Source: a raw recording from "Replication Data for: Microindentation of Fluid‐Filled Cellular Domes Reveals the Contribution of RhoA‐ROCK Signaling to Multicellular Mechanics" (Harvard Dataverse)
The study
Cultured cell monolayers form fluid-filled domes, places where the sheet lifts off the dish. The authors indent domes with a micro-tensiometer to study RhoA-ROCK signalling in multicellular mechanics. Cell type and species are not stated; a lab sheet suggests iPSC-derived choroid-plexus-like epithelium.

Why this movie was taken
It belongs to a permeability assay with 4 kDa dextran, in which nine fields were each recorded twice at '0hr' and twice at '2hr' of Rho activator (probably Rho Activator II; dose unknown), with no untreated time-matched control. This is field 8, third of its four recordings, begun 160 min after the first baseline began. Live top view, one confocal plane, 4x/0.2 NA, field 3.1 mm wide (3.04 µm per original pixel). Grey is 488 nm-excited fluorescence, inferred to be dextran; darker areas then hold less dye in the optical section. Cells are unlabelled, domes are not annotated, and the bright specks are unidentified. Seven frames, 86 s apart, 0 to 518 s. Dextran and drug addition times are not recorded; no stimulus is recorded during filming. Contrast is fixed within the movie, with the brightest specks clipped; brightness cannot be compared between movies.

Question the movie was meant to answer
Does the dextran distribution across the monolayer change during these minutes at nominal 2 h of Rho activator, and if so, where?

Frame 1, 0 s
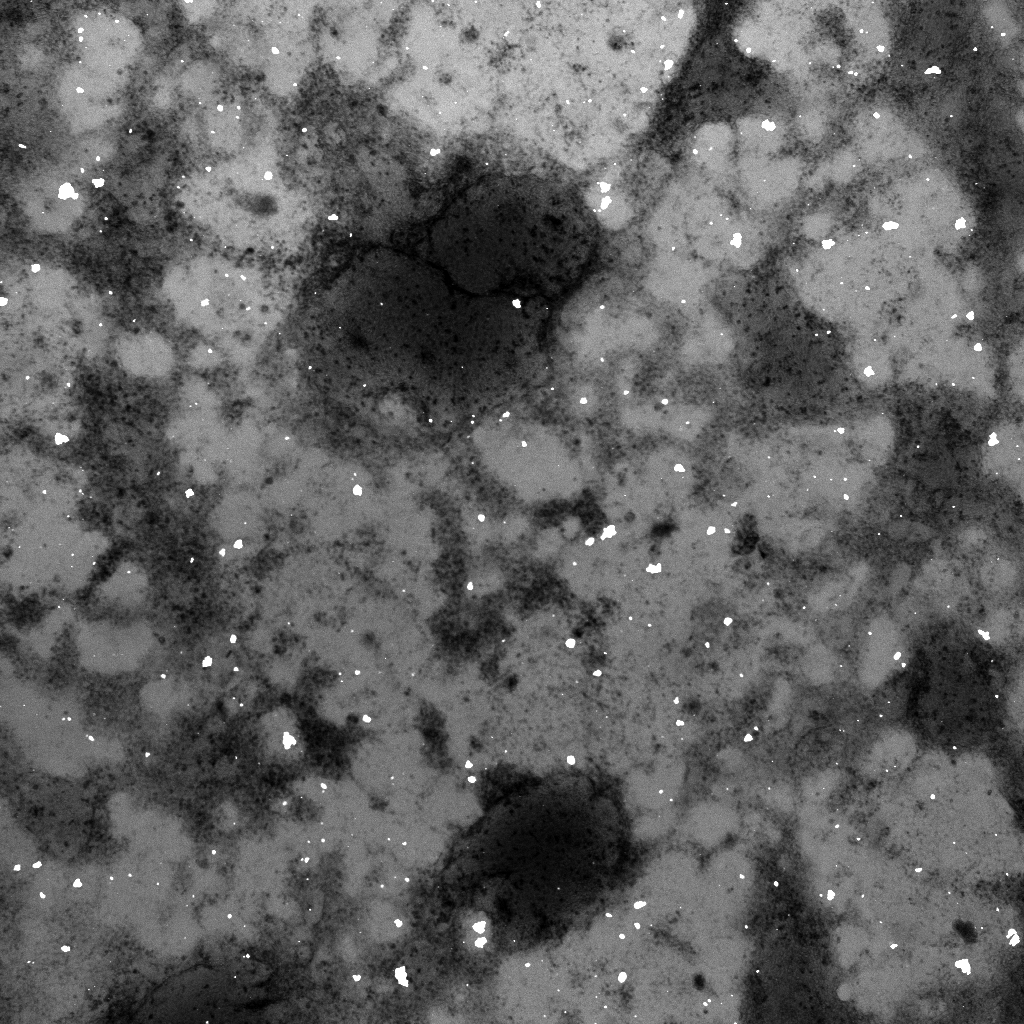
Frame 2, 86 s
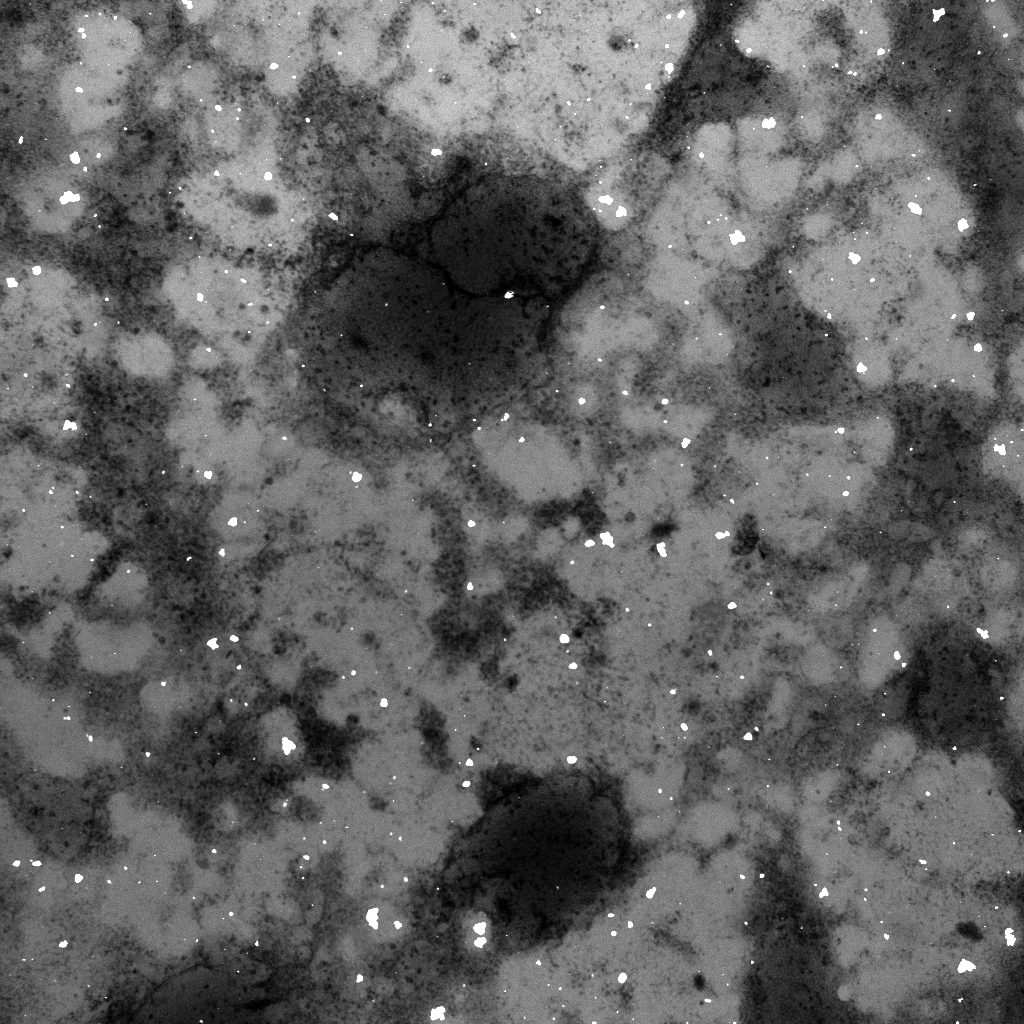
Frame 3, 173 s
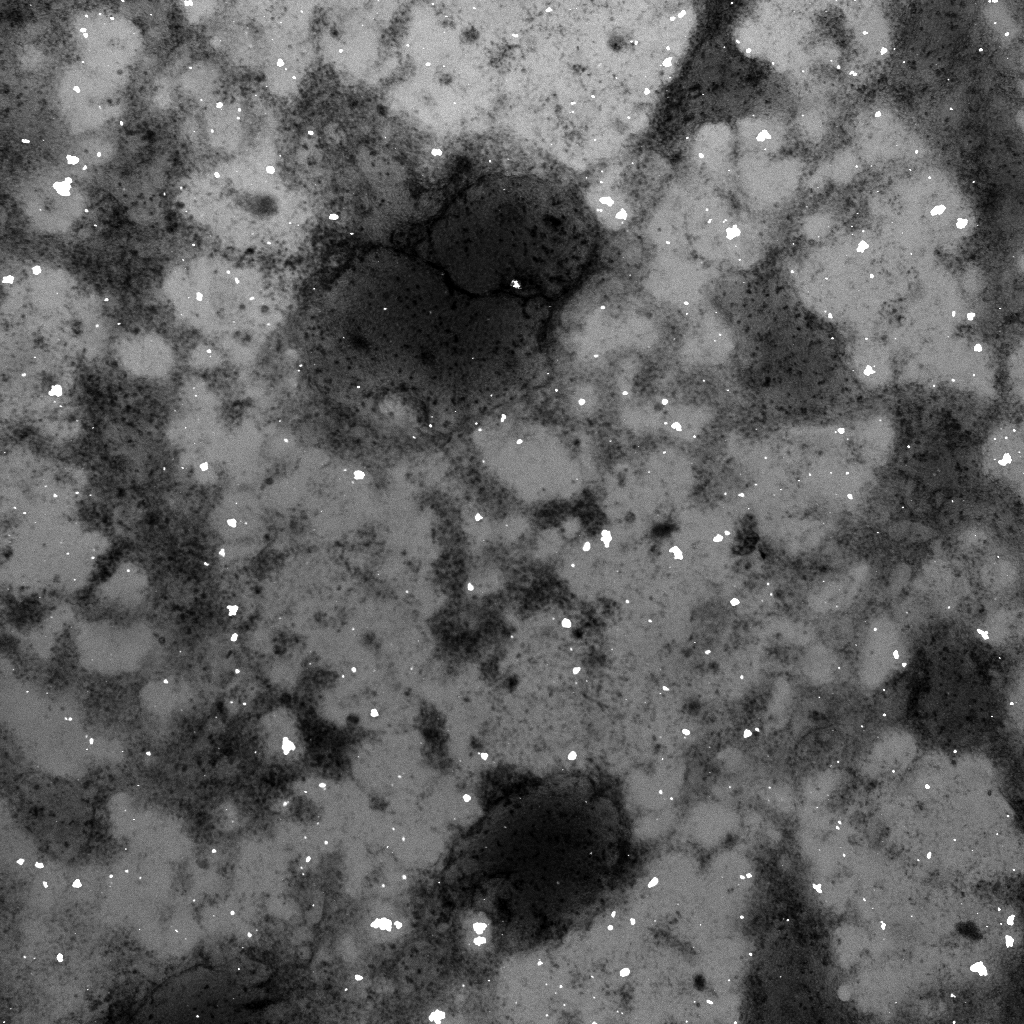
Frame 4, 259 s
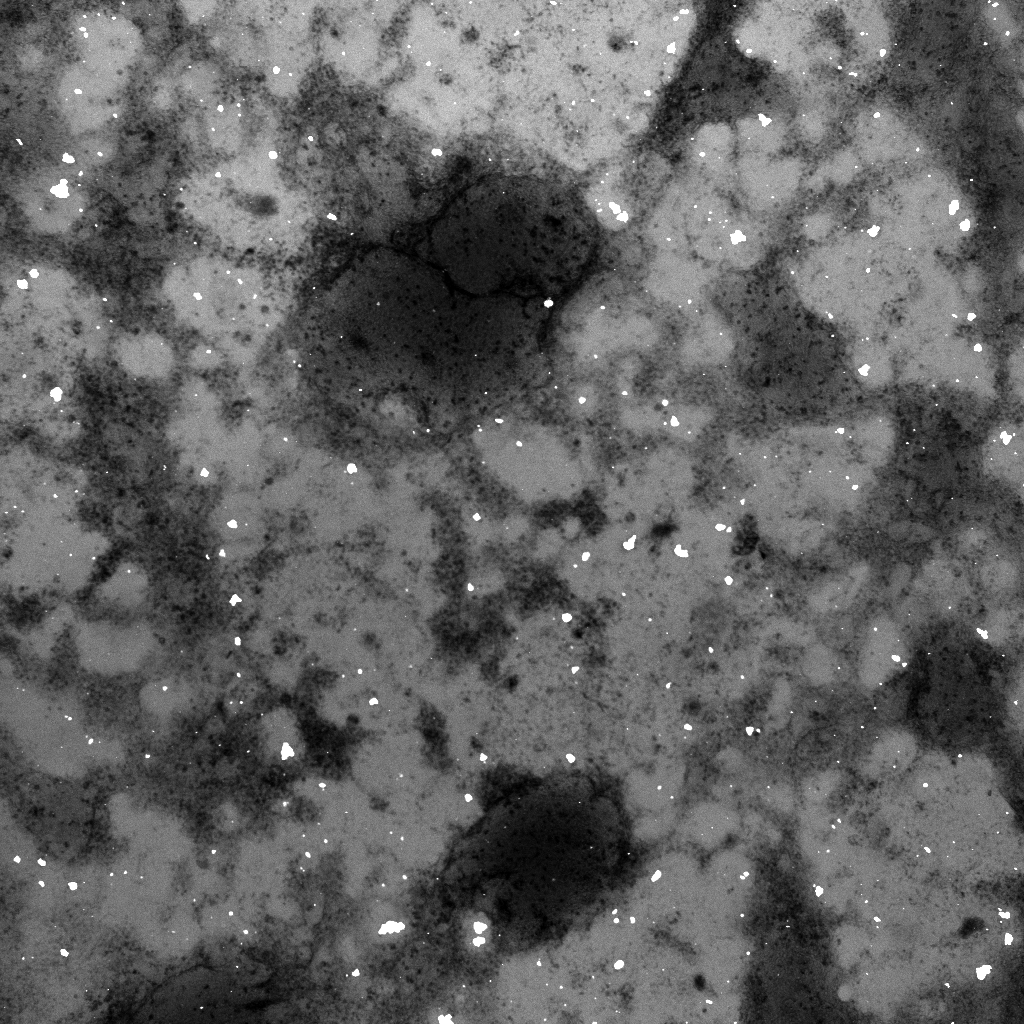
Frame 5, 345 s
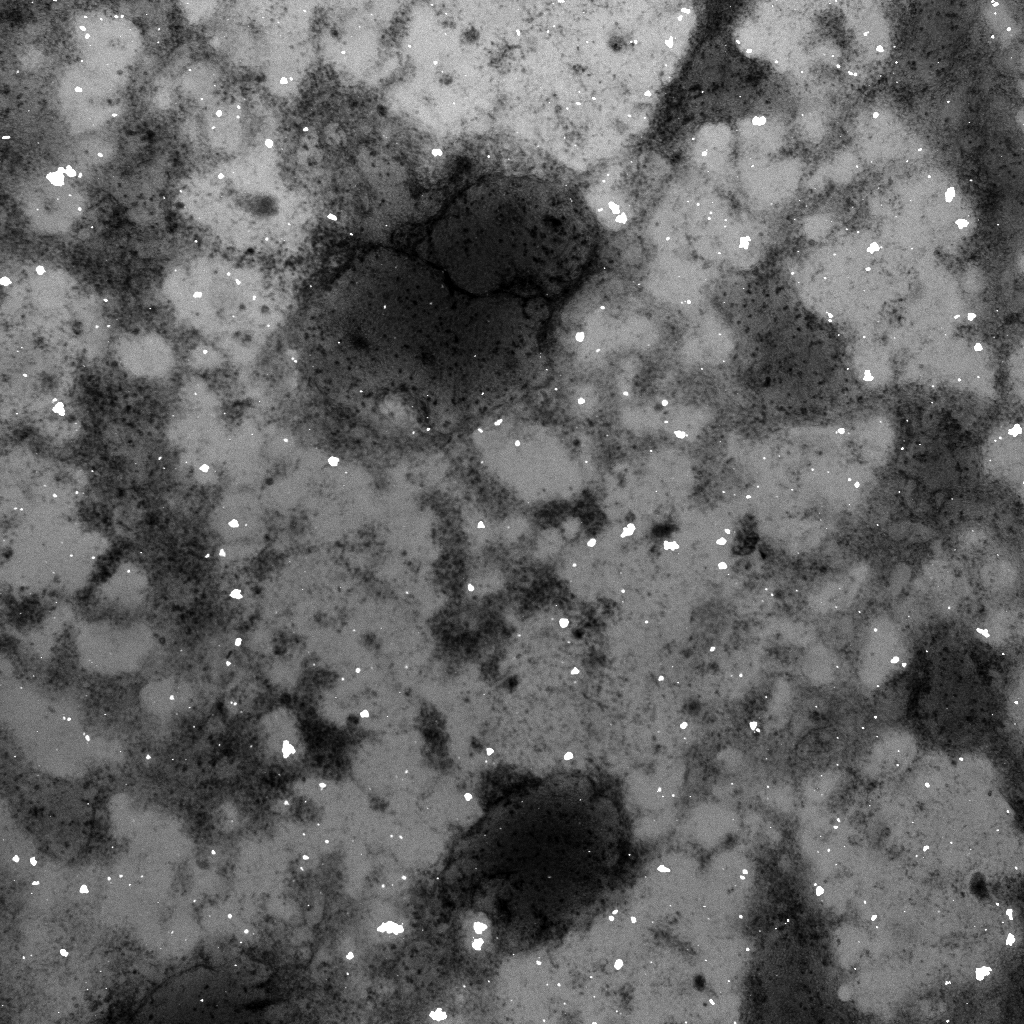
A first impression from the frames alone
A dye-rich pocket persists inside the margin of a dye-poor compartment. Frames: a pocket about 100 µm across stays brighter than the compartment around it in all seven frames. It is partly bounded by a dark arc, and no brightness spreads inward. Established: free 4 kDa dextran crosses 100 µm within about a minute or so, so an open source inside the dome fluid should make a widening halo. Inference: the pocket is walled off from the dome lumen. It could be an infolding of the roof open to the medium, a small leaky blister, or a spot where the sheet is pinned down so that medium fills the dip. If it is a pinned spot, it shows how attachment shapes a dome.

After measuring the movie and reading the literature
Bright dip at a fluid blister's edge
One spot about a tenth of a millimetre wide at the edge of a fluid-filled blister in a cell sheet stays as bright as the dyed liquid outside for nine minutes, perhaps because the sheet dips there and outside liquid fills the dip, though the sheet's height was not measured.

Sheet height, attachment and closure cannot be tested in this movie: there is one plane, no membrane label and no bleaching. What follows separates what is seen from what is inferred.

Domes form where a cell sheet lifts off the dish over fluid. The dyed medium is probably above the sheet, so lifted regions look dark and low ones bright. The reader pointed to one bright pocket near the far edge of the larger of two adjoining dark compartments.

The pocket is real in 7 of 7 frames: 113-120 µm across, nearly motionless and not clipped. Its centre, about 129 grey units, is close to the medium over the outside monolayer (123-128) and far above the dome core (23-25). Inward, brightness falls to 41 at the dark arc, rises to 62, then falls to 30. Free spread from one source would not produce that dip, so a barrier or a sheet slope is likely (inference). Its place inside the dome is less sure: the outer side closes only at thresholds of 0.765 of the field median or above, not at 0.73.

The lack of spreading is only partly upheld. The dome brightens by about 1-2 grey units over nine minutes. Next to the pocket the rise exceeds about 93% of matched dark windows elsewhere in two of three brightness bins, which is suggestive but within the null. A new source of 5% of the contrast would have shown; a weaker or long-steady one would not.

The likeliest reading, about 70%, is a low spot of the sheet filled by medium. One speck apparently moves 56 µm into the pocket between frames 3 and 7. This is a single case picked after the fact, though chance links of that size are uncommon. A sealed blister, a cell clump and a slow leak remain possible. Whether the sheet is pinned, folded or simply lies between lobes is unknown.

Under the same rule, bright holes enclosed by dark dome regions occur in 3 of 5 other movies, from 2 of 4 fields, and in both 0 h movies. Some are notches or hold specks. In field 2, 5 of 5 chosen patches are still brighter than their surroundings at 2 h, but two contain clipped specks, and their local correlation is no better than random windows. The whole scene persists; the patches are not special.

The record does not mention the pocket and the paper could not be read. The nearest work opened shows that designed weak-adhesion motifs set a dome's base. What is left as new is one unproven natural candidate. A z-stack with a membrane label would decide.

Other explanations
1) Sealed blister that has taken up dye, about 12%. For: arc, stability. Against: must have reached outside brightness; the one speck suggests a dip open to medium, unless it passed above. Needs FRAP or z-stack.
2) Fluorescent cell clump or dye stuck above the roof, about 8%. Against: not brighter than medium, not clipped, similar texture to surrounding monolayer. Needs a label.
3) Dye source open to the lumen, about 5%. Against: dip at the arc. For: brightening near the pocket at roughly the 93rd percentile of the null and a static dye-richer shoulder beside it (53-60 against about 29-35 farther off at 160-260 µm from the edge). A steady or below-5% leak cannot be excluded. The reader's 'widening halo' argument is weak so long after the start, though dye addition time is unknown.
4) Drift, focus, saturation or repeated frames, under 5%.
Within the best explanation, a pinned patch inside the footprint, an infolding, and a gap between lobes wholly outside the lumen cannot be separated.

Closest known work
PMC10329037 (opened in passages): nearest. MDCK sheets delaminate from low-fibronectin motifs and the lumen base follows the motif. Same: attachment sets where a dome lifts. Differs: designed footprints; no dye-filled dip in the passages read. Left as new: at most one naturally occurring candidate dip, with attachment unproven.
PMC10690596 (opened in passages): AFM of domes beside tightly adherent monolayer. Same: dome over fluid next to attached sheet. Differs: no dextran or dip in the passages read.
PMC6398478 (not opened; opening of abstract): epithelial detachment in tubes; a lead only.

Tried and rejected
First island search was too permissive: 28 hits in the main movie. Replaced by an enclosed-hole count at four thresholds, which depends on threshold.
Local correlation of field 2 patches as evidence of persistence: withdrawn after random windows gave the same or higher.
Claim of no inward brightening: narrowed after the matched null.
Static brighter shoulder as a steady leak halo: neither shown nor excluded, since a shallow sheet slope would look the same.
Projection or excerpting: frames are single confocal planes, not projections. The median over frames was used for maps, but the pocket is in each frame. The thick optical section could make sheet height look like dye content, and this cannot be undone. Linear contrast clips only specks.

